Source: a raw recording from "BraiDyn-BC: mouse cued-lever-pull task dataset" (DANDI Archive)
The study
Water-restricted, head-fixed mice learn over 15 sessions to pull a lever with the right forelimb within 1 s of a tone and hold it for a water drop, while the dorsal cortex is imaged. The collection relates cortex-wide activity to movement and learning.

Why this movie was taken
It is one of many routine recordings, not chosen for its content. Awake male VG1-GC#61 (VGluT1-Cre::Ai162, 113 days old), training day 3. GCaMP6s in excitatory neurons reports population calcium, not single cells, through the intact skull. Olfactory bulbs at top, visual cortex at bottom, left hemisphere on the left. Left panel: blue-excited fluorescence, fixed contrast. Right panel: blue minus violet dF/F against each pixel's 25th percentile in the clip, -4.6% (black) to +20.6% (white); some blood-flow signal remains on vessels. The clip covers 0-59.4 s, 199 frames about 0.3 s apart, each averaging 9 raw frames. Tones (0.2 s): 3.8, 10.7, 19.9, 31.5, 45.5, 55.5 s; water: 4.2, 20.3, 31.9, 46.0 s (none after the 10.7 and 55.5 s tones, pulls too short). Lever pulls and licks also occur outside trials. Spatial scale not recorded.

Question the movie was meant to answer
Does cortical activity change around tones, pulls, licking and water, and if so where and when?

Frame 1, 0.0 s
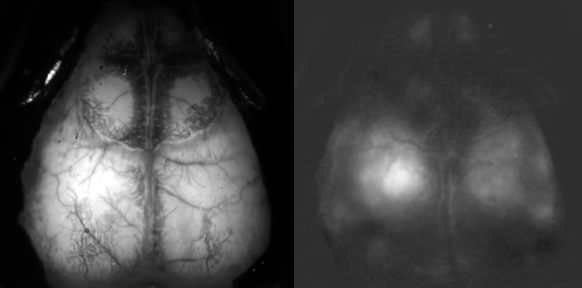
The filmed system is the dorsal cortex of an awake mouse, both hemispheres seen through intact skull, with the olfactory bulbs ahead and visual cortex behind. Excitatory neurons carry GCaMP6s, which brightens as spiking and synaptic input raise calcium. Each pixel pools many cells and their neurites, and the sensor takes roughly 0.4-0.7 s to lose half its signal in other transgenic mice [PMC4177405], so it tracks regional activity rather than spikes. Normally, sensory areas receive input through the thalamus, motor and premotor areas help drive movement, and each forelimb is represented mainly in the opposite hemisphere. The experiment asks how these areas respond as a mouse still learning links tone, right-forelimb pull, licking and water.

The cortex is already active, 3.8 s before the first tone. Excitatory population calcium is high in left parietal cortex, probably limb or trunk somatosensory cortex judging by its position, with a weaker, broader rise at the matching right-hemisphere site. Midline frontal cortex and most of posterior cortex are near baseline, and the bulbs are only slightly raised. The left bias fits recent right-limb movement, such as a postural adjustment; no lever pull is recorded here, so any pull must have come before the clip. One frame cannot show the cause. Faint vessel outlines reflect residual blood-flow signal, though the broad focus is too large and area-shaped to be a vessel.

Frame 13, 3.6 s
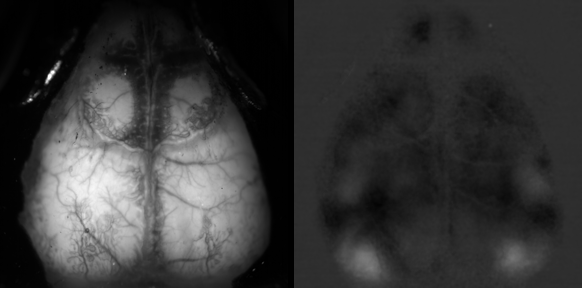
The parietal activation ends and visual cortex becomes the most active region, all before the first tone. Calcium in the left limb/trunk focus is still high at 0.6 s, drops sharply by 1.2 s and is nearly gone by 2.4 s, while the weaker right-hemisphere rise has mostly faded by 1.2 s. That speed fits GCaMP6s clearing after a brief burst of excitatory firing, so the earlier activity was a passing event. No pull or lick is recorded and body load is low, about half the session average or less, so a driving movement was either small or over before the clip began.

Posterolateral visual cortex rises first on the left, at about 1.2 s, then on both sides by 1.8 s, and stays active, with fluctuations, to 3.6 s. Matched foci suggest spontaneous activity coordinated through the callosum or shared thalamic drive: in other mice sitting still, ongoing cortical activity is largely bilateral [PMC6510533]. Eye movements or a visual stimulus could also do this. Frontal motor areas stay at or below baseline, giving no sign of strong preparation for a pull. The bulbs also fall below baseline, possibly through changed sniffing or residual blood-flow signal.

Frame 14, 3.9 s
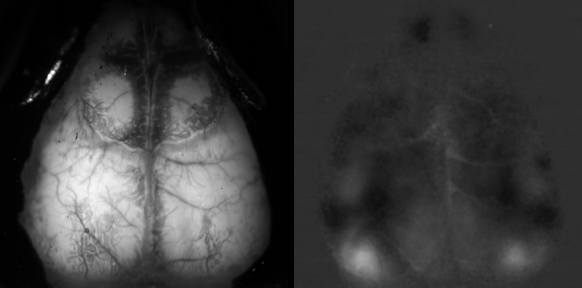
The cortex shows at most a weak, broad response just after the first tone at 3.8 s, as the mouse begins to act: the first lever and lick contacts come at 4.0 s, probably within this averaged frame. Calcium rises slightly on both sides of the posterior midline, in probable retrosplenial and medial visual cortex, and the frontal motor areas move from below baseline back toward it. This spread could be the start of arousal or movement-related input reaching many areas at once, but it is small, and spontaneous activity could also cause it. No focal rise marks left forelimb motor cortex, and none is clear at the lateral edge nearest auditory cortex, most of which probably lies out of view.

The posterolateral visual foci strengthen further, most on the left, from about 4% to 6.6% above baseline. They preceded the tone, so it did not start them, though tone, movement or arousal could be adding to them. The midline sinus and its side branches brighten together within about 0.3 s. That pattern follows vessels, so it probably reflects blood-volume change or slight brain motion rather than neuronal calcium.

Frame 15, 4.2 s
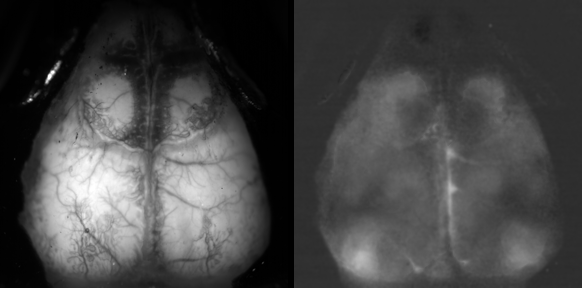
The frontal and sensorimotor cortex now activates on both sides as the mouse makes a rewarded pull: lever and lick contacts began at 4.0 s and water comes at 4.2 s. Within about 0.3 s, calcium rises in anterolateral frontal cortex, probably secondary motor cortex, and laterally toward forelimb and orofacial sensorimotor cortex. The rise is broader on the left, as expected for a right-forelimb pull, but the right joins in almost as strongly. The mouse licks and pulls almost together, so the two cannot be separated here; in other work anterolateral motor cortex holds a face/mouth field active during licking and overlaps the rostral forelimb area [PMC10255067]. Posture and arousal could add to it. Medial frontal cortex lags, and faint paired parietal patches, probably limb or trunk cortex, also appear. Water arrives too late to explain most of this rise.

The visual foci keep strengthening, now within broader posterior activity. The sinus brightens strongly along its right edge without darkening along its left, so blood-volume change explains it better than sideways brain movement.

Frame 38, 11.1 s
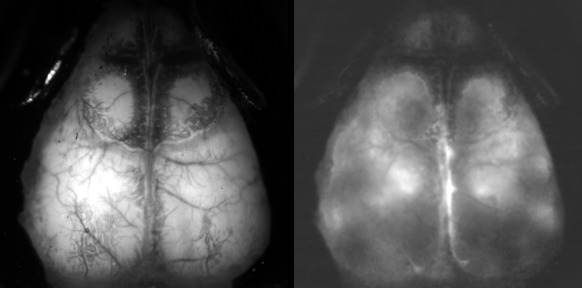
The cortex goes through reward-period activation, quiets, then activates again more strongly around the second tone. Visual foci peak with the frontal and sensorimotor response at 4.5-4.8 s, then weaken, while bilateral frontal and sensorimotor calcium persists to 6.6 s. The mouse keeps pulling intermittently to 6.0 s and licking to 6.4 s, so continued action, plus slow GCaMP6s decay, probably sustains it. Foci at both posterolateral margins, perhaps whisker or auditory-border cortex, build from about 7 s, with left visual cortex and the bulbs. By 8.7 s limb cortex is below baseline, leaving these and small paired medial frontal patches. No tone, pull or lick is recorded then, so the pattern is spontaneous or linked to movement the sensors miss, such as whisking.

Sensorimotor calcium rises from about 9.0 s and is already strong at 10.5 s, when licking starts, before the 10.7 s tone. Sound therefore did not start this activation. By 11.1 s the parietal limb/trunk foci are intense, more so on the left, while visual cortex is low. Body load is more than twice the session average, so the mouse is moving, though it has not yet pulled the lever. The sinus brightens again with this activation, as it did at 4.2 s, consistent with blood-volume change.

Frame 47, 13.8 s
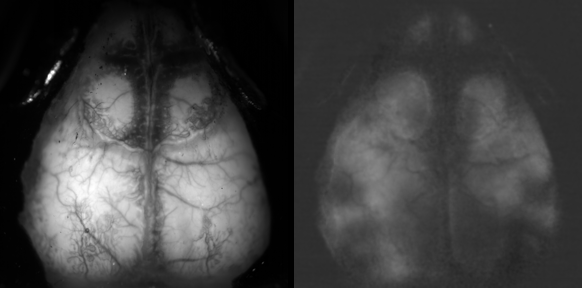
The cortex sustains the limb activation for nearly two more seconds, then winds down without water. The mouse makes its pull, too short for water, at 11.7-12.3 s and licks until 12.4 s. Limb calcium was already near its peak, so the pull did not start it. The paired parietal foci stay high to about 12.9 s, fading sooner on the left, and frontal-sensorimotor cortex falls mainly between 12.9 and 13.5 s. Reward consumption therefore isn't needed for activity to outlast the tone by 2 s; the pull, unrewarded licking and other body movement, plus slow GCaMP6s decay, are likely causes.

Left visual cortex joins at 11.4 s, peaks at about 11.7 s and fades by 13.8 s, with only a small, brief match on the right. Unlike the earlier paired foci, this could reflect right-field input, perhaps from the moving limb or lever, though it rises before the pull and one-sided spontaneous activity is possible. A right lateral focus, probably whisker or orofacial somatosensory cortex, strengthens from 12.0 to 13.2 s, more weakly mirrored on the left, suggesting face movement.

The sinus dims sharply by 12.0 s while limb calcium remains high, so its signal follows blood volume or motion rather than neuronal calcium.

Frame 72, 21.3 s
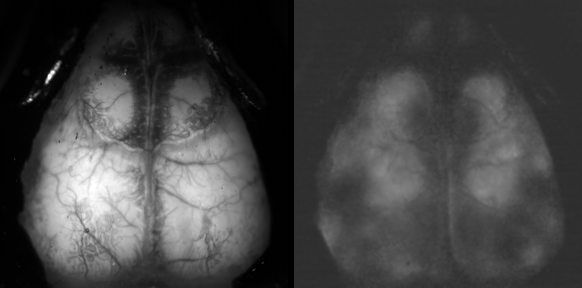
The cortex quiets, makes a brief limb response, shows a spontaneous-looking bilateral pattern, then activates for the third, rewarded trial. Frontal and limb calcium is near baseline by 15.0 s. A brief lever contact at 15.1 s is followed by limb calcium on both sides, about 5% left and 3% right at 15.6 s, without frontal activation. A small movement, or its sensory feedback, can thus engage limb cortex alone. Both areas are below baseline by 17.4 s. Visual cortex stays active in patches: right at 15.0 s, left at 17.4 s, then both at 18.9 s, left stronger. Left visual activity without a pull weakens my suggestion that the earlier left focus came from seeing the limb or lever.

At 18.9 s, paired medial frontal and lateral foci border limb cortex that is suppressed mainly on the left, much as at 8.7 s. Frontal calcium peaks at 19.2 s and limb cortex starts rising by 19.2-19.5 s, before the 19.9 s tone. This activation therefore begins ahead of the cue, through self-paced movement, arousal or perhaps preparation. It strengthens once the mouse licks and pulls, from 20.0-20.1 s, still before water, and peaks at 20.4-20.7 s. At 21.3 s, anterolateral frontal and limb calcium persists while medial frontal cortex fades, as licking and the pull continue.

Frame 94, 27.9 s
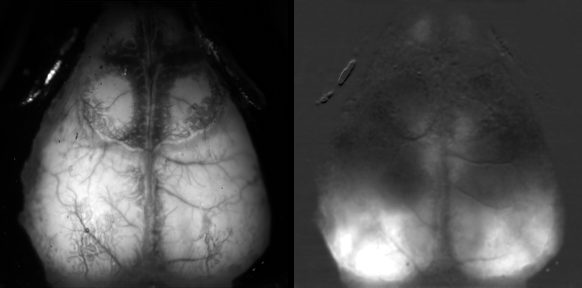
The cortex finishes its reward response, activates twice more without a tone, then switches to the strongest visual activation so far. At 22.5-23.4 s, limb and medial calcium falls to or below baseline while anterolateral frontal and lateral, probably orofacial, cortex stays raised, more on the left. Licking stopped at 22.3 s but the lever is held to 23.5 s, so holding a pull does not need raised limb-cortex calcium. After a brief lever contact at 23.8 s, sensorimotor cortex rises out to the posterolateral margins by 24.6 s, and most areas are quiet by 25.2 s. Limb cortex then activates again alone at 25.8-26.1 s, with no lever or lick contact; body load is about twice average, so other body movement is likely. Only weak parietal patches remain at 26.7 s. Visual cortex stays low until then.

A lever contact at 27.0 s brings a small limb rise, then visual cortex on both sides surges from 27.3 to 27.9 s to roughly 20% above baseline, left stronger, with a weaker midline rise, probably retrosplenial and adjacent medial cortex. Sensorimotor cortex stays low. Visual input, eye opening or strong spontaneous activity could cause this. Outlined hardware shows a tiny whole-image shift, which would change visual brightness by less than 1%.

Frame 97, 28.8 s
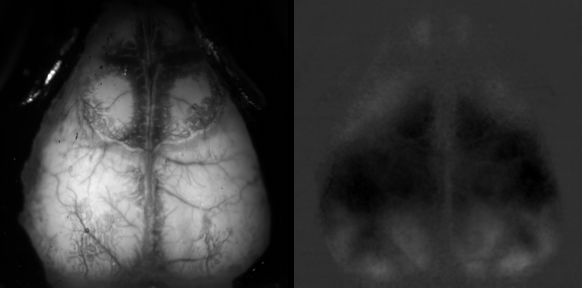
The visual burst collapses, and cortex-wide excitatory activity falls to one of its quietest states yet, 2.7 s before the next tone. Visual calcium more than halves between 27.9 and 28.2 s, especially on the left. That is quicker than the usual GCaMP6s half-decay of roughly 0.4-0.7 s [PMC4177405], so firing probably dropped below its resting level rather than simply ending its burst. The burst and its fall are equally clear before blood-flow subtraction, and the accompanying image shift is tiny, so both belong mainly to calcium. Weak paired visual patches outlast the burst. They flank a darker central zone, clearest on the left, perhaps primary visual cortex quieting before its neighbours.

Between 28.5 and 28.8 s, limb, lateral (probably whisker) and medial frontal cortex dip below baseline on both sides, while anterolateral frontal cortex stays slightly above. In limb cortex the blood reference barely changes as the calcium signal falls, so a shared drop in excitatory drive is likely, as in stillness or a synchronized silent phase.

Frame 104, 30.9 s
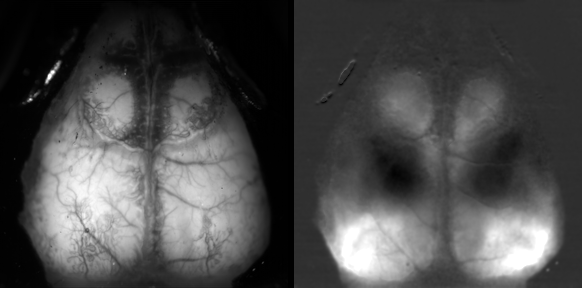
The cortex falls deeper into silence, then rebounds with another intense visual burst, before the 31.5 s tone. From 28.8 to 29.4 s, calcium drops below the display floor in limb and lateral sensorimotor cortex, then in lateral visual cortex. Medial posterior cortex, probably retrosplenial and medial visual, drops much less. The fall lies in the calcium-sensitive fluorescence itself, with little change in limb cortex's blood reference, so a shared pause in excitatory firing is the likely cause. Most areas return toward baseline by 30.0 s.

Anterolateral frontal cortex recovers first, at 29.7 s, followed by left posterolateral cortex at about 30.0 s. Visual cortex rises on both sides at 30.6 s and surges by 30.9 s, about as strongly as at 27.9 s but more evenly, with retrosplenial and medial frontal cortex joining. No pull or lick is recorded and body load is low, which favours spontaneous firing, visual input or an internal arousal change over a large body movement. The tiny whole-image shift cannot explain it.

Limb cortex looks suppressed throughout, most on the left, resembling the 8.7 and 18.9 s pattern. Part of this depth now comes from the blood-flow subtraction, since uncorrected limb fluorescence is near baseline at 30.9 s.

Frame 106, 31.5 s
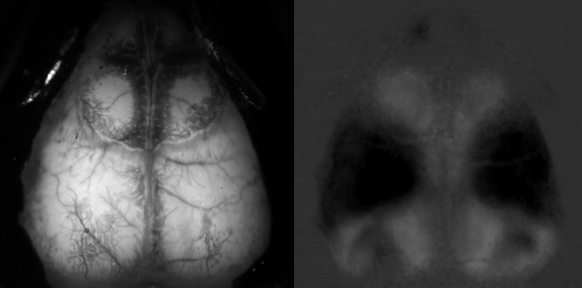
The visual burst collapses as sensorimotor cortex falls into a deep, wide silence, so the fourth tone, at 31.5 s, meets a cortex with no visible build-up to a pull. Suppression grows outward from the paired limb foci at 31.2 s, and by 31.5 s it takes in lateral, probably whisker and orofacial, cortex on both sides. A shared loss of thalamic or cortical drive is probable, though nearly half of the limb trough comes from a blood-signal change in the subtraction, so it is shallower than it looks.

Visual calcium drops most between 30.9 and 31.2 s, again to less than half. By 31.5 s a quiet core, perhaps primary visual cortex, lies inside a still-raised surround on both sides. This repeats the 27.9-29.4 s sequence of visual burst, visual collapse and sensorimotor silence about 3 s later. The two areas may be linked by a shared spontaneous or arousal process, but two cases cannot show a regular rhythm.

Frontal cortex fades but stays slightly raised. No tone response is visible yet, but this frame is too close to tone onset to exclude one.

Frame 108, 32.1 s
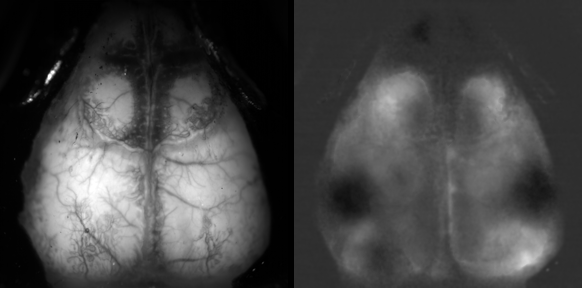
The cortex breaks out of its silence within about 0.3 s of the tone and takes on the pattern of a rewarded pull: licking starts at 31.6 s, the lever moves at 31.7 s and water comes at 31.9 s. By 31.8 s, calcium has risen strongly in anterolateral frontal cortex on both sides, more on the left, as at 4.2 s, while limb cortex has only just returned to baseline. Limb and forelimb cortex rise above baseline by 32.1 s, slightly more on the right despite the right-forelimb pull. Deep suppression just before the tone thus did not prevent a successful pull. Tone-driven arousal, the pull and lick commands, and limb feedback probably all contribute.

Recovery is uneven. Paired posterior lateral foci, probably whisker cortex, stay suppressed, while medial frontal cortex slips back by 32.1 s. Visual cortex strengthens posterolaterally on the right but little on the left, perhaps spontaneously.

The sinus brightens again, as in earlier pulls. The image barely shifts, so blood-volume change is likelier than sideways brain motion, and neither explains the broad recovery.

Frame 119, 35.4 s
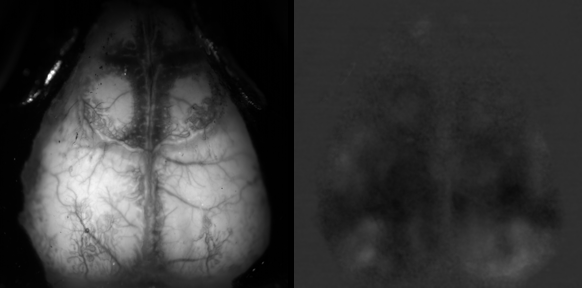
The cortex carries the rewarded-pull response for about 2 s after water, then shuts down into another quiet state. Calcium builds in paired limb cortex by 32.7 s while anterolateral frontal cortex stays high, and visual cortex falls on both sides. Medial frontal and probable whisker cortex stay low at first, so movement does not activate the whole cortex uniformly. By 33.6 s, medial frontal cortex, lateral (probably orofacial) foci and the bulbs have also risen. The mouse pulls again at 33.6-33.8 s and licks until 34.0 s; with face movement and sniffing, this could explain the late recruitment.

Frontal and limb calcium fades by 34.8 s, once pulling and licking have stopped, at a pace fitting GCaMP6s clearance, while the lateral foci outlast it faintly. Left posterolateral cortex activates briefly at 34.2 s without a right match, possibly from lateralized input or spontaneous firing.

At 35.1 s paired visual patches flash to about 4-5%, weakening by 35.4 s behind suppressed limb and whisker cortex, as if spontaneous activity is resuming while body load is low. Limb activation did follow the 30.9 s pattern, but the tone intervened, so preparation remains unproven.

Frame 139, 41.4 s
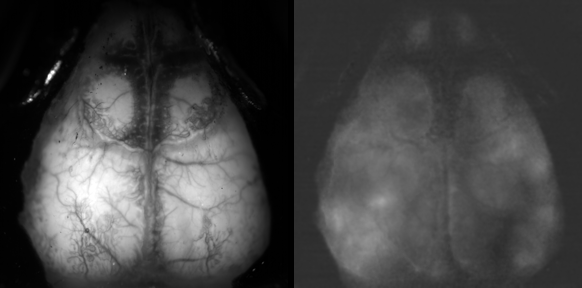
The cortex goes through two activation cycles without a tone or water, so neither is needed for broad recruitment. At 36.3 s, frontal and sensorimotor calcium is suppressed on both sides, leaving paired posterolateral visual foci, stronger on the right. The mouse then makes an uncued pull at 36.8-37.6 s and licks from 36.9 to 37.9 s. Frontal and limb cortex rise together from 36.9 s and are strongly active by 37.2-37.5 s, with lateral, probably orofacial, cortex and the bulbs strengthening by 38.1-38.4 s. Medial frontal cortex was not raised at 36.3 s, so the earlier paired pattern is not required before limb activation.

Most areas are quiet by 39.3 s, when left visual cortex is deeply suppressed while a right visual focus persists, so the hemispheres can decouple.

From 39.9 s, midline cortex, probably retrosplenial and adjoining medial frontal, rises with both visual foci, left stronger, before a brief lever contact at 40.5 s. Limb calcium follows from 40.8 s, then a hemisphere-wide rise by 41.4 s, with a compact left parietal focus at a site also raised at 38.4 s, perhaps trunk or whisker cortex. A brief lick contact and above-average body load make movement, with arousal, a likely driver.

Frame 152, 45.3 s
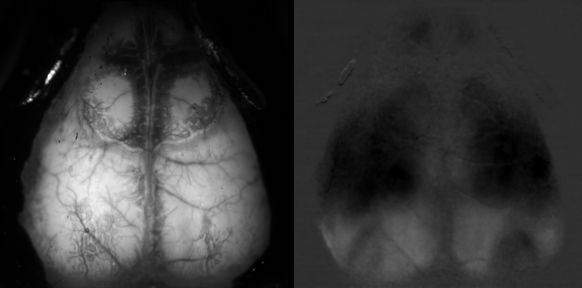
The cortex winds down from its uncued activation, then goes through a third visual burst followed by sensorimotor silence, just before the 45.5 s tone. Calcium stays broadly raised to 42.0 s. By 42.6-43.2 s, medial frontal and midline areas fade, leaving paired limb and lateral, probably orofacial, foci, which fits a movement that is ending. The bulbs fade by 44.1 s, perhaps as sniffing slows.

Weak paired visual patches at 44.1 s grow by 44.4 s into an intense bilateral surge by 44.7 s, saturating the display on the left, with medial frontal and retrosplenial cortex joining while limb cortex fades, dipping below baseline at 45.0 s. By 45.3 s the surge has collapsed, sensorimotor cortex is profoundly suppressed, and a quiet visual core reappears, clearest on the right. The surge is just as large before blood-flow subtraction and the image shift is far too small to produce it, so it is mainly calcium. No pull or lick is recorded and body load is low. The roughly 14 s gap since the last burst shows no fixed rhythm; internal arousal changes, eye events or spontaneous synchronized firing could trigger each burst.

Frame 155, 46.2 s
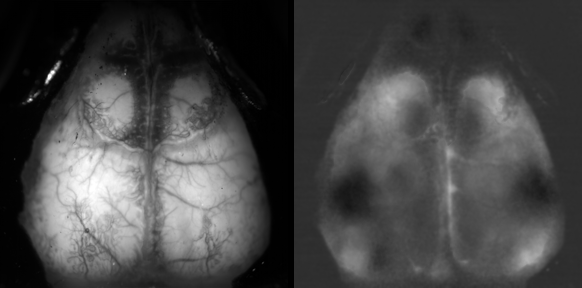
The frontal cortex leads the escape from silence as the mouse makes another rewarded pull, after the 45.5 s tone. Licking starts at 45.7 s and the pull at 45.8 s. At 45.6 s, calcium begins a faint rise in anterolateral frontal cortex on both sides while limb and probable whisker cortex are at their most suppressed and visual cortex is still falling. By 45.9 s, about when water arrives (46.0 s), frontal activity is strong, about 6-8%, and most limb cortex has only returned near baseline. This order fits a motor or licking command followed by limb feedback. However, suppressed limb cortex may simply take longer to recover, and tone, lick and pull fall within too few frames to separate.

The pattern closely repeats 31.5-32.1 s: paired whisker foci stay suppressed and medial frontal cortex stays low, so recruitment is again selective. Profound sensorimotor silence has now preceded two successful pulls. Posterolateral cortex brightens by 46.2 s, mostly on the right, perhaps through visual input or arousal.

The sinus brightens as in other pulls, probably through blood-volume change, and the sharp frontal edges follow vessels, so they need not be area borders.

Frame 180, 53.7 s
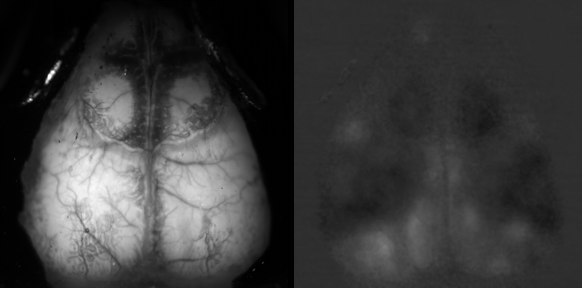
The cortex completes its rewarded-pull response, nearly returns to baseline, then runs another activation cycle without a tone or water. By 47.4 s, paired limb cortex has joined anterolateral frontal cortex at high calcium, while medial frontal and probable whisker cortex stay low, so recruitment is still selective. Frontal calcium falls by 48.6 s, around the end of licking at 48.4 s, as a left parietal focus intensifies and the bulbs rise, probably with continued limb movement and sniffing. Left visual cortex is suppressed, and by 49.5-49.8 s mainly a right visual focus stands out, again showing that the hemispheres can decouple.

The mouse makes an uncued pull at 50.3-50.7 s and licks briefly. Calcium rises broadly on both sides from 50.4 s, strongest in the limb foci, while the sinus brightens; body load is about twice average. Frontal cortex has dropped below baseline by 52.5 s while limb cortex stays raised. Frontal cortex thus shuts off first in both cycles, perhaps because licking or motor drive ends before limb feedback, though at 22.5-23.4 s frontal activity outlasted limb activity, so the order is not fixed.

At 53.7 s, visual patches, stronger on the left, and probable retrosplenial cortex emerge behind suppressed limb and whisker cortex, 1.8 s before the last tone.

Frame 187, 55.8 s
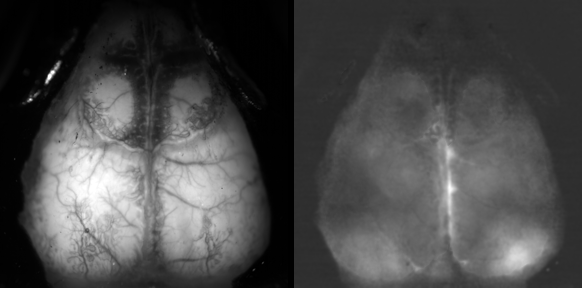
The cortex builds visual and medial frontal activity before the last tone, then switches within about 0.3 s to a diffuse activation around it. Visual calcium grows on both sides from 54.3 s, surging first on the right at 54.6 s, then on the left at 54.9 s, and is strong on both by 55.2 s. Paired medial frontal patches and a right lateral focus, probably whisker cortex, then border suppressed limb cortex, as at 8.7 and 18.9 s. All of this precedes the 55.5 s tone, and body load is the lowest of the clip, so sustained visual activity can arise while the mouse sits still.

The mouse licks and pulls from 55.6 s, too briefly for water. By 55.8 s, limb and anterolateral frontal cortex have risen on both sides, limb cortex more, and the medial frontal patches no longer stand out. The rise is more uniform than in the two preceding rewarded trials, where frontal cortex led; arousal, general movement, licking or the short pull could drive it. Right visual cortex stays active, without the usual collapse, so widespread silence is not required before this response.

The sinus brightens strongly across its width, as in other movements, which favours blood-volume change.

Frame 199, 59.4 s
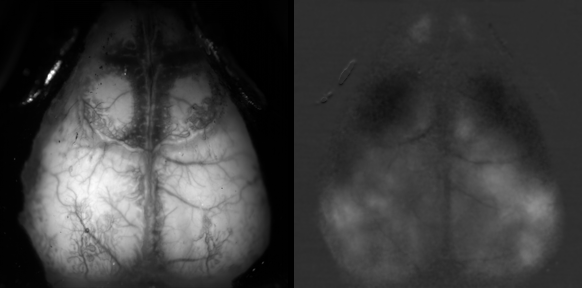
The cortex turns its diffuse rise into the selective pull-like pattern, then hands activity to lateral sensory areas, again without water. Visual cortex peaks with the early rise at 56.1 s, right stronger, then fades. At 56.4 s, calcium is high in anterolateral frontal and limb cortex, with left limb cortex leading, which fits the right-forelimb pulls, including a second at 56.6-56.9 s; right limb cortex catches up by 57.0-57.6 s. Medial frontal and probable whisker cortex stay lower, so the uniform rise I stressed at 55.8 s was only a brief onset. Body load is the highest of the clip.

Licking ends at 57.0 s and frontal cortex declines from about 57.3 s, before limb cortex does, as the bulbs brighten. By 58.8 s, paired posterolateral foci, probably whisker or auditory-border cortex, surge beside limb calcium that is still raised, and medial frontal cortex recovers. Whisking with sniffing could explain this pairing, though no face is seen.

Limb calcium then falls, unevenly, and by 59.4 s anterolateral frontal cortex is below baseline while the posterolateral foci persist, weaker. Reward is therefore not needed for the frontal-limb sequence; movement, licking and arousal remain its likeliest drivers.

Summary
Excitatory neurons across dorsal cortex exchange input with one another, the thalamus and the opposite hemisphere, so movement, sensation and arousal recruit many areas together. GCaMP6s reports this as regional calcium, blurred over about a second. Here, the cortex moved between a few mostly bilateral states. Limb cortex was active at 0 s and visual cortex by 1.8-3.6 s, both before any tone. Around rewarded pulls (4.2, 20.1, 32.1 and 46.2 s), calcium rose in anterolateral frontal and limb cortex and outlasted water by about 2 s, while pulling or licking continued. Similar activation accompanied the unrewarded tones (11.1 and 56.4 s) and uncued pulls (37.5 and 50.7 s), and followed brief lever contacts or other movement at about 15.6, 24.6, 25.8 and 41.4 s. Between these episodes, visual cortex became active, with intense bursts at 27.9, 30.9 and 44.7 s, each followed by low sensorimotor calcium. The movie ended with posterolateral foci, probably whisker or auditory-border cortex, behind suppressed frontal cortex.

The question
The movie answers partly. Activity clearly changes around trials: frontal-sensorimotor calcium rises within about 0.3-0.4 s of the 3.8, 31.5, 45.5 and 55.5 s tones, and frontal cortex leads limb cortex most clearly at 31.8 and 45.9 s, after a silent phase. The response then spreads and fades over 2-3 s. It is not specific to tone or water: limb activation began before the 10.7 and 19.9 s tones, persisted unrewarded to 12.9 and 57.6 s, and appeared with uncued pulls. Limb and frontal calcium rose and fell with body load across the clip, whereas visual calcium did not, so movement, licking and arousal are the likeliest drivers of the first. Licking and pulling begin only about 0.1-0.3 s after most tones, so tone, pull and lick effects cannot be separated at 0.3 s per frame, and rises begin before water. Six trials cannot show learning.

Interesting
1. Visual bursts gave way to sensorimotor silence within about 0.6-1.5 s (27.9-29.4, 30.9-31.5, 44.7-45.6 s), yet rewarded pulls followed the last two. No pull or lick accompanied the peaks. The burst-silence sequence recurs, though not every time, in two other sessions of this mouse. It could be an arousal-linked or synchronized silent state from which cortex recovers quickly. Confidence in the sequence is good: image shifts were far too small to make the bursts, although blood-flow subtraction deepens the 31.5 s trough. Brief abnormal discharges, seen in some GCaMP6 lines [PMC5604087], are a less likely alternative, since those usually favour anterolateral cortex. Add pupil and face video, and record field potentials and spikes.

2. A quiet core, perhaps primary visual cortex, lay within a raised surround after these bursts (28.8, 31.5, 45.3 s), with similar cores in other sessions and another mouse. It could mean that primary and higher visual areas shut off at different times. Confidence is moderate in the pattern, low in the area names; map retinotopy and repeat in darkness.

3. Frontal cortex faded before limb cortex with or without water (48.6-49.2, 52.5, 57.3-57.9 s), but the order reversed at 22.5-23.4 s, when limb cortex was quiet while the lever was still held. Frontal activity may follow licking or motor drive, and limb activity changing movement rather than steady force. Both causes are guesses. Align to pull and lick offsets, and compare passive limb movement or frontal silencing.

